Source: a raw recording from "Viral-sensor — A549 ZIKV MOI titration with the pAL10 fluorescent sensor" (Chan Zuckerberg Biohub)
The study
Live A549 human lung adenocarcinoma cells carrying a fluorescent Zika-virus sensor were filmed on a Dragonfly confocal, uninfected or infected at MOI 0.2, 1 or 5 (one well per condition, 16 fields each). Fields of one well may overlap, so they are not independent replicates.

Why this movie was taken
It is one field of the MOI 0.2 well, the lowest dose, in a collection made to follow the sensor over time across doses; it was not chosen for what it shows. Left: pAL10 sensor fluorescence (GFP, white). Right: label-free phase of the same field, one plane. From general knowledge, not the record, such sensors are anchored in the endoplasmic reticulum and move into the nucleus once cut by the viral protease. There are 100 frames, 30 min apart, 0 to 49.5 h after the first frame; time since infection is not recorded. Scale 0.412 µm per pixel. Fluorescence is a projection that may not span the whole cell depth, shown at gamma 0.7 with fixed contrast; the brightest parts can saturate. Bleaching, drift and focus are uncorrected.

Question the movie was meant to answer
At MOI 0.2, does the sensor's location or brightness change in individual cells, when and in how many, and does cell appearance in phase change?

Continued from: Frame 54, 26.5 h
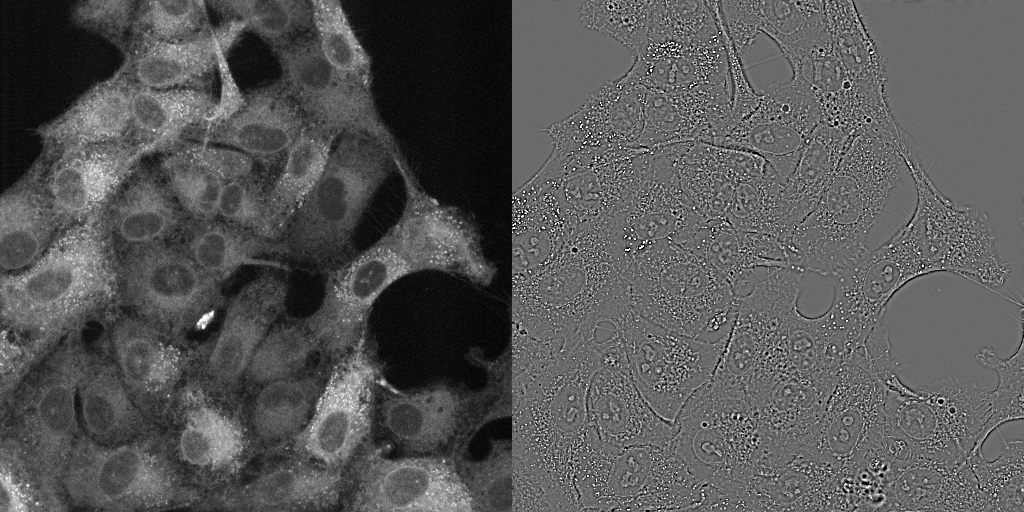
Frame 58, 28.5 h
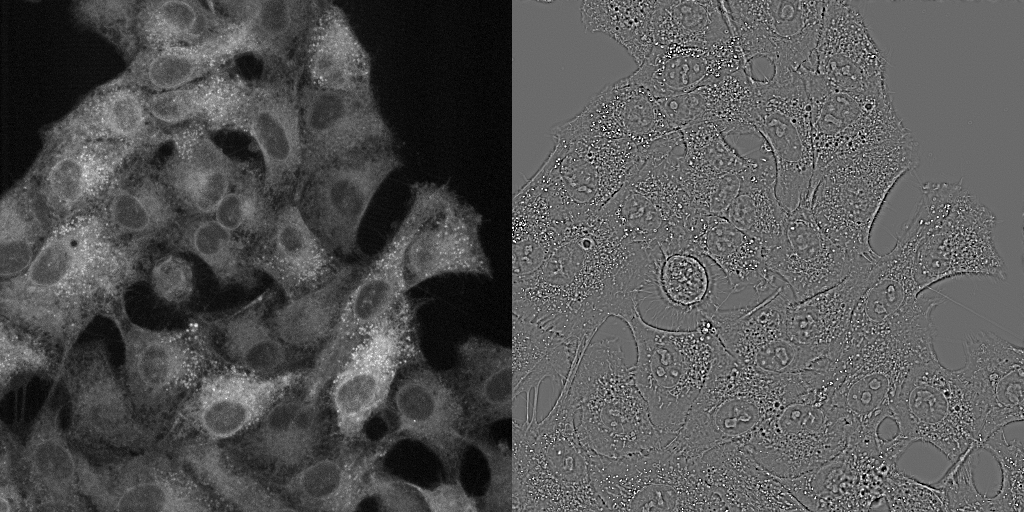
A mid-colony cell rounds up, probably to enter mitosis, and no resolved nucleus shows convincing GFP filling. It is still spread at 27.5 h with a patchy, dark nucleus. By 28 h it has withdrawn onto radial retraction fibres, and by 28.5 h it is a compact sphere. Its retreat opens space around it. No chromosome plate or daughters are visible yet, so early death remains possible, and mottled sensor inside so round a cell does not report protease.

The saturated body I read as a severed tail persists to 28 h, then leaves only small dots by 28.5 h. Membrane rupture, with loss of GFP, or break-up and uptake by neighbours would fit such an abrupt loss.

At the open edge, the bridging cell's thin tether lets go by 28.5 h, so the enclosed gap opens outward. The speckled cell below spreads upward against its neighbour, while the bright lower cell re-extends a protrusion by 28 h. Its sensor covers the nucleus at 27.5 h but outlines it clearly again by 28.5 h, favouring overlying ER over import.

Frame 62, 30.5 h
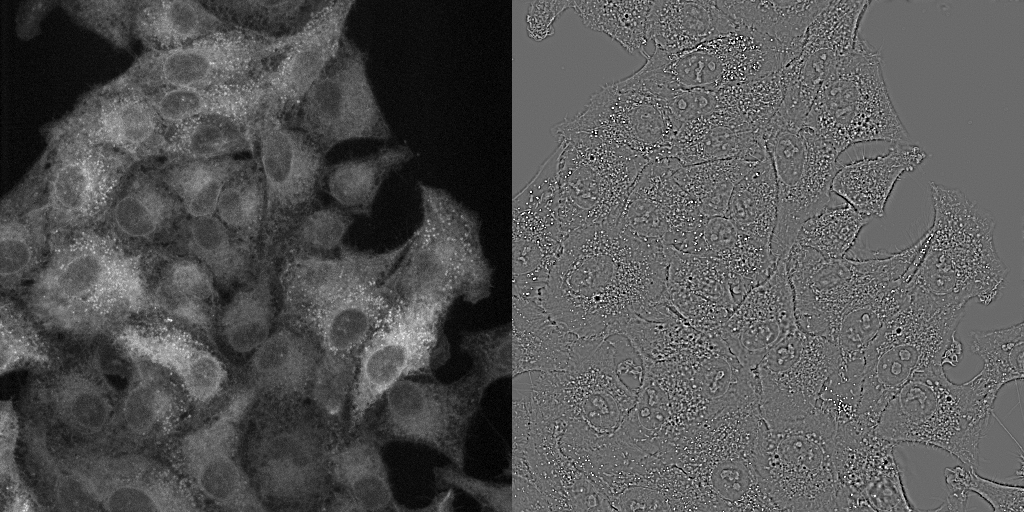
Two mitoses run through the sheet, and resolved nuclei still exclude sensor. The dim cell on the bay's concave margin is spread at 29 h. By 29.5 h it has rounded, with chromosomes aligned as a dark, sensor-free bar typical of metaphase; by 30 h it has become two ruffling daughters. At 30.5 h these respread, one extending outward, perhaps along retraction fibres left by the mother.

The mid-colony sphere blebs at 29.5 h, which alone could suggest death, but two apposed bodies take its place at 30 h and flatten by 30.5 h. It therefore probably divided, with blebbing during cytokinesis, making my early-death alternative unlikely.

The bright lower cell reaches toward the small bright dots at 29 h, then advances into the gap with its nucleus trailing. An intense dot lies at its leading tip, weakly supporting uptake of the fragment, although simple contact is possible. Its nucleus loses contrast but never outshines the surrounding ER. Neighbours spread and close most of the mid-colony gap.

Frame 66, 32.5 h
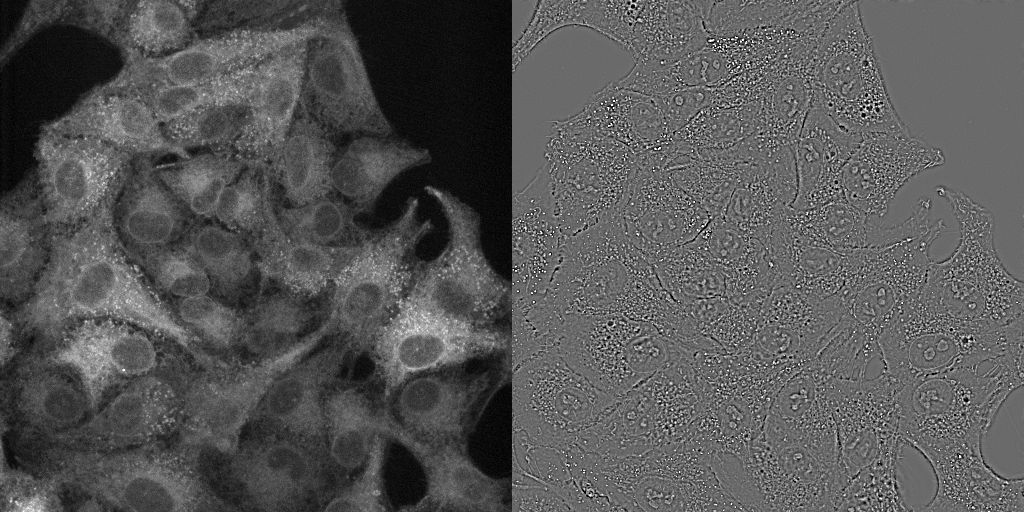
The cells around the open bay reorganise their protrusions, and no resolved nucleus shows GFP filling. The speckled edge cell loses its broad outer lamella by 31 h and tapers to a point. A cell across the bay sends out a thin process that forks by 32 h and nearly meets that point by 32.5 h. This could be the start of re-bridging, but contact is not yet clear.

The bright lower cell spreads outward, and its nucleus, low in contrast at 31 h, is sharply sensor-poor by 32.5 h, again favouring overlying ER. At 31 h a sensor-free pocket in this cell coincides with a refractile body, perhaps debris being engulfed or a vacuole; the pocket is gone by 31.5 h.

The two daughters beside the bay have flattened, with clear nuclear outlines by 32.5 h, so they completed mitosis normally. Deeper in the sheet, one cell progressively extends a long process between neighbours, and the dense-ER cell moves with its ER ahead of a clear nucleus, favouring migratory polarity over a viral factory.

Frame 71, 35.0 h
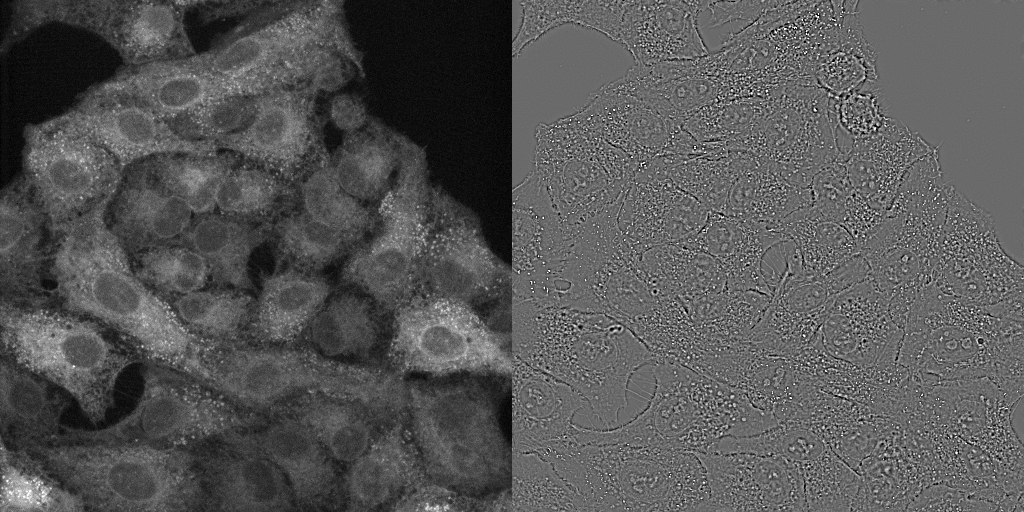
The sheet's cells close the open bay while one edge cell divides, and nuclei across most of the sheet still exclude sensor. The exception is near the top border: one nucleus, about three-quarters as bright as its cytoplasm at 34.5 h, has drawn level with it at 35 h as the cytoplasm dims. Early sensor cleavage is possible, but one frame cannot exclude overlying ER. A second bright body also touches the border at 34 to 34.5 h, too cut off to identify.

The two processes I thought might re-bridge do meet by 33 h. The cells behind them spread into a broad shared front by 33.5 h, and the upper cell joins by about 34.5 h, leaving a nearly continuous margin.

Above, the granular edge cell pulls away from its neighbour by 34 h, rounds around dark, sensor-free chromatin by 34.5 h, and is two compact daughters by 35 h. Mitotic rounding probably loosened its contacts. Gaps also open beside the left dense-ER cell by 34.5 h and in mid-colony by 35 h, crossed by fine fibres in phase.

The elongated lower cell withdraws its diagonal process by 33 h, then extends along a new path beneath the bright cell.

The speckled cell's nucleus shows bright internal lines at 33.5 and 34.5 h but not between, so focus on envelope folds is likelier than import.

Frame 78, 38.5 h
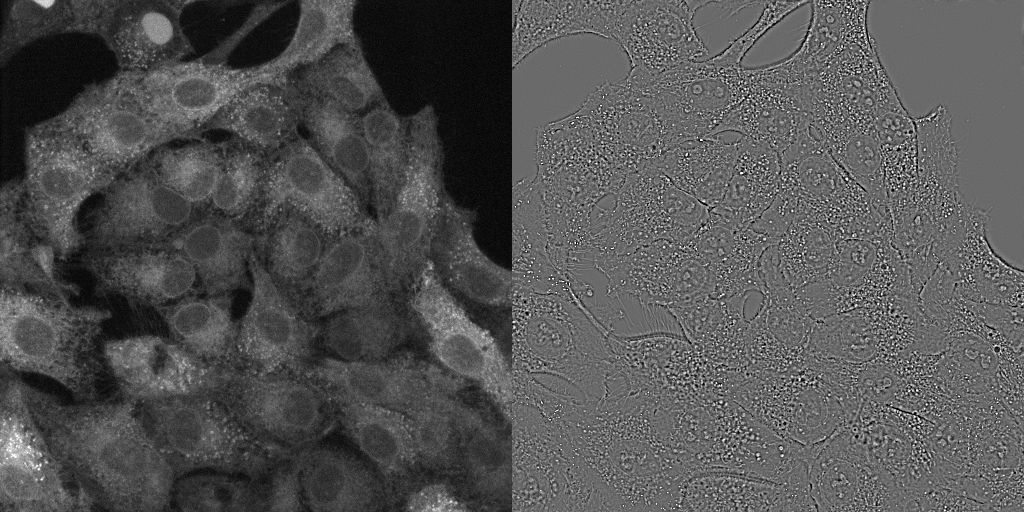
A cell near the top border now gives the first sensor conversion that can be followed from its start, which suggests active viral protease. Its nucleus, level with its cytoplasm at 35 h, edges ahead by 35.5 h and is about three times brighter by 38.5 h, as a smooth, filled oval. Nuclear signal roughly doubles from 34.5 h while the cytoplasm falls to about half and becomes a dim, punctate pattern. That lasting, opposite shift fits GFP cut from the ER and imported, rather than overlying membrane or mitosis. In phase the cell stays spread and granular, with no evident rounding or death. One cell cannot show whether infection was primary or spread. A second very bright body at the border is cut off and unresolved.

Elsewhere nuclei remain sensor-poor. The long cell at the left thins its upper tail, then between 38 and 38.5 h contracts onto retraction fibres around dark, irregular, sensor-free chromatin, probably entering mitosis; its retreat opens a gap. The two edge daughters have respread by 35.5 h.

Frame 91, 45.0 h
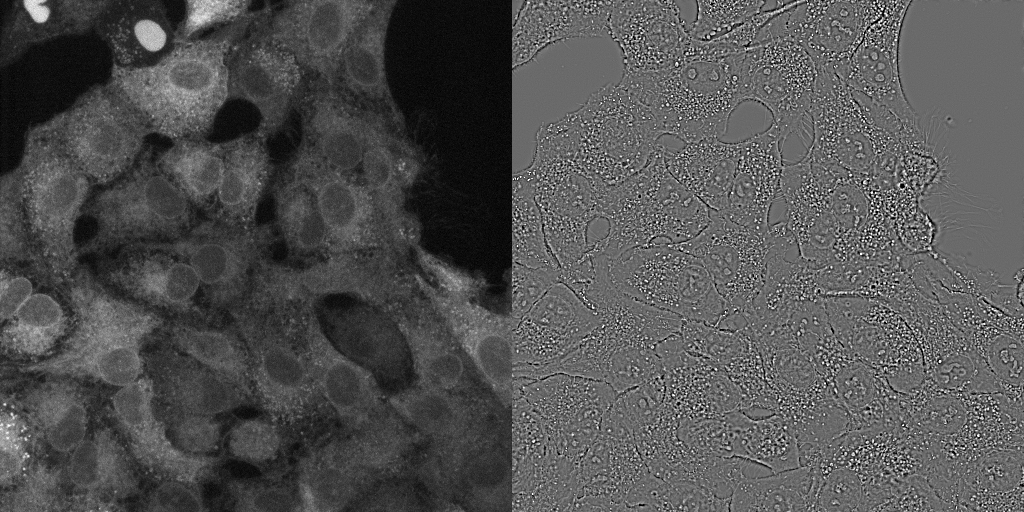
The first converted cell keeps its nucleus intensely filled through 45 h while its cytoplasm dims further, so cleavage appears sustained. It stays spread and granular in phase, without evident death. The very bright border body beside it now shows a smooth, lobed outline within dim cytoplasm, making it a probable conversion with an irregular nucleus or two apposed nuclei. Local spread or infected sister cells could explain such neighbours, but the border hides their history.

Elsewhere proliferation continues. The cell rounding at 38.5 h has produced two daughters by 39.5 h, whose spreading seals the gap. The left dense-ER cell shows sensor-free chromatin at 43 h and two daughters by 45 h; their brighter nuclei are probably post-mitotic. A cell below it also contracts around dark chromatin at 43.5 h. The open-edge cell, still spread at 44 h, has become two rounded bodies with retraction fibres, probably daughters partly above the imaged depth.

A mid-colony cell grows very dim without nuclear filling, so low expression or sensor loss is likelier than cleavage.

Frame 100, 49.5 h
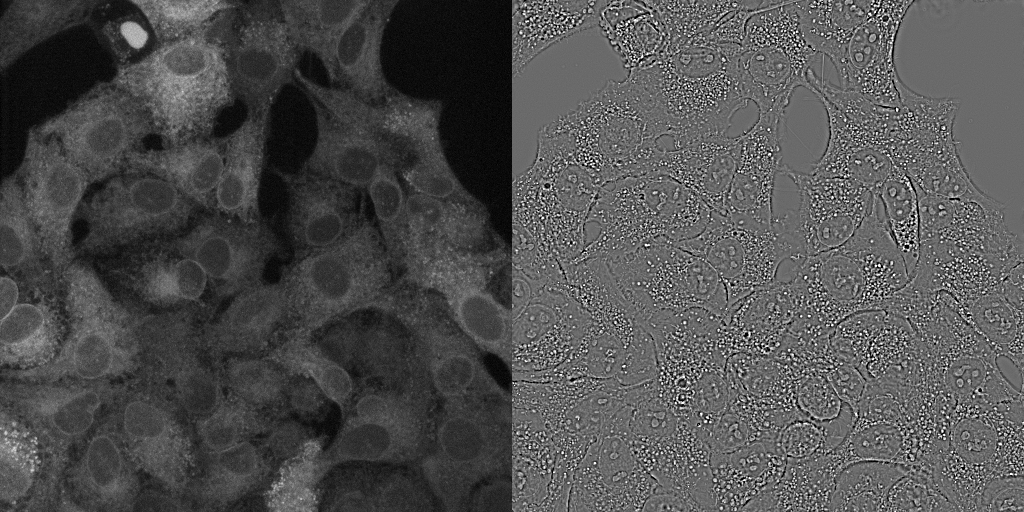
The first converted cell now seems to be failing. From about 46 h it draws in, with a coarsely granular phase outline and small blebs along its free margin. Its filled nucleus shrinks from about 120 to about 78 µm² by 49.5 h. The nucleus does not get brighter as it shrinks, so its total GFP in view falls by nearly half, through leakage, breakdown, or a thicker cell lifting partly out of the imaged depth. This could be an early Zika cytopathic effect, but another stress fits too, and final death is not yet visible.

The probable converted neighbour is in view at 46.5 h. At 47 h its cell turns refractile while the bright body, undimmed, is half across the border, and by 47.5 h it is gone, so withdrawal from the field is likelier than rupture.

The uninvolved sheet keeps proliferating with sensor-poor nuclei. The very dim mid-colony cell rounds by 47 h and becomes two dim daughters by 47.5 h, which flatten together, favouring low expression over sensor cleavage. The open-edge daughters respread by 46 h, confirming division, and rebuild a smooth margin. One rounded cell lower down at 49 h is probably two daughters by 49.5 h.

Conversion therefore remains rare here: one convincing cell and a few partly seen border candidates, with no wider spread visible.

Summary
A549 cells hold the GFP sensor on ER and nuclear envelope, so an intact nucleus stays darker than its surroundings. In sensors of this type, Zika protease frees GFP to enter the nucleus. The sheet behaved mostly as a healthy, motile epithelial culture. Cells closed and reopened gaps, switched fronts and rears, and divided repeatedly (7–14 h, 18–20 h, 22–23 h, 28–30 h, 34–35 h and later). Mitosis, compact daughters and overlying ER blurred nuclear contrast without lasting import. One cell died at 9–9.5 h without clear prior conversion.

At 13–14.5 h a smooth, filled body at the top border, in a flat cell with dim cytoplasm, was probably an already converted nucleus. Nearby, a nucleus about three-quarters as bright as its cytoplasm at 34.5 h drew level at 35 h and was three times brighter by 38.5 h. It stayed filled while its cytoplasm dimmed, as sustained cleavage predicts. A neighbour was probably converted by 45 h but was out of view by 47.5 h. From about 46 h the first followed cell became compact and blebbed, and its nucleus shrank by about a third, possibly an early cytopathic effect. Surrounding cells kept dividing with sensor-poor nuclei.

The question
Partly answered. Sensor location changes convincingly in one cell, from about 35–35.5 h to 49.5 h. Border bodies at 13–14.5 h and, from 34 h, beside this cell (lobed by 43.5–47 h) are probable conversions; they may not be separate cells, because identity is lost outside the field. Most resolved nuclei are still sensor-poor at 49.5 h. One uninfected field shows no lasting filled nucleus, whereas an MOI 1 field ends with at least a dozen, some lobed with dim cytoplasm, which supports reading these as infection-linked. The whole sheet also dims late in both this field and the uninfected one, so that dimming alone is not cleavage. The converted cell looked ordinary in phase for roughly ten hours, then became compact and coarsely granular; final death was not seen. This movie cannot supply a conversion rate because cells divide, move and cross the border. Without time since infection or viral staining, it cannot separate primary infection from spread, or prove that unconverted cells are uninfected.

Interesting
1. Many unconverted cells carry bright sensor puncta at 23 and 30.5 h that are sparse at 0 h. Their density rises about two- to threefold by 20–27 h and falls again by 49.5 h, and one uninfected field follows nearly the same course, so infection is not needed. ER turnover into lysosomes, sensor aggregation or light stress could explain them. The trend is fairly clear, although late dimming may exaggerate the fall; the cause is uncertain. Lysosome and ER-phagy markers, with less-illuminated controls, would test this.

2. The converted cell's nucleus roughly doubles in brightness between 34.5 and 38.5 h while its cytoplasm halves. Import of a finite sensor pool is likely, but reduced synthesis or ER loss may contribute. I am fairly sure of the redistribution, unsure of its balance. Integrated intensities through the full cell depth, a protease inhibitor and an uncleavable sensor would test it.

3. A bright strand, probably severed from a migrating cell (22–26.5 h), later broke into dots, one of which lay at a neighbour's leading tip at 30.5 h. Neighbours might take up such remnants, perhaps carrying viral material if the donor were infected. Severing is probable; uptake is speculative. Mixed two-colour cultures with membrane and pH-sensitive labels would test it.

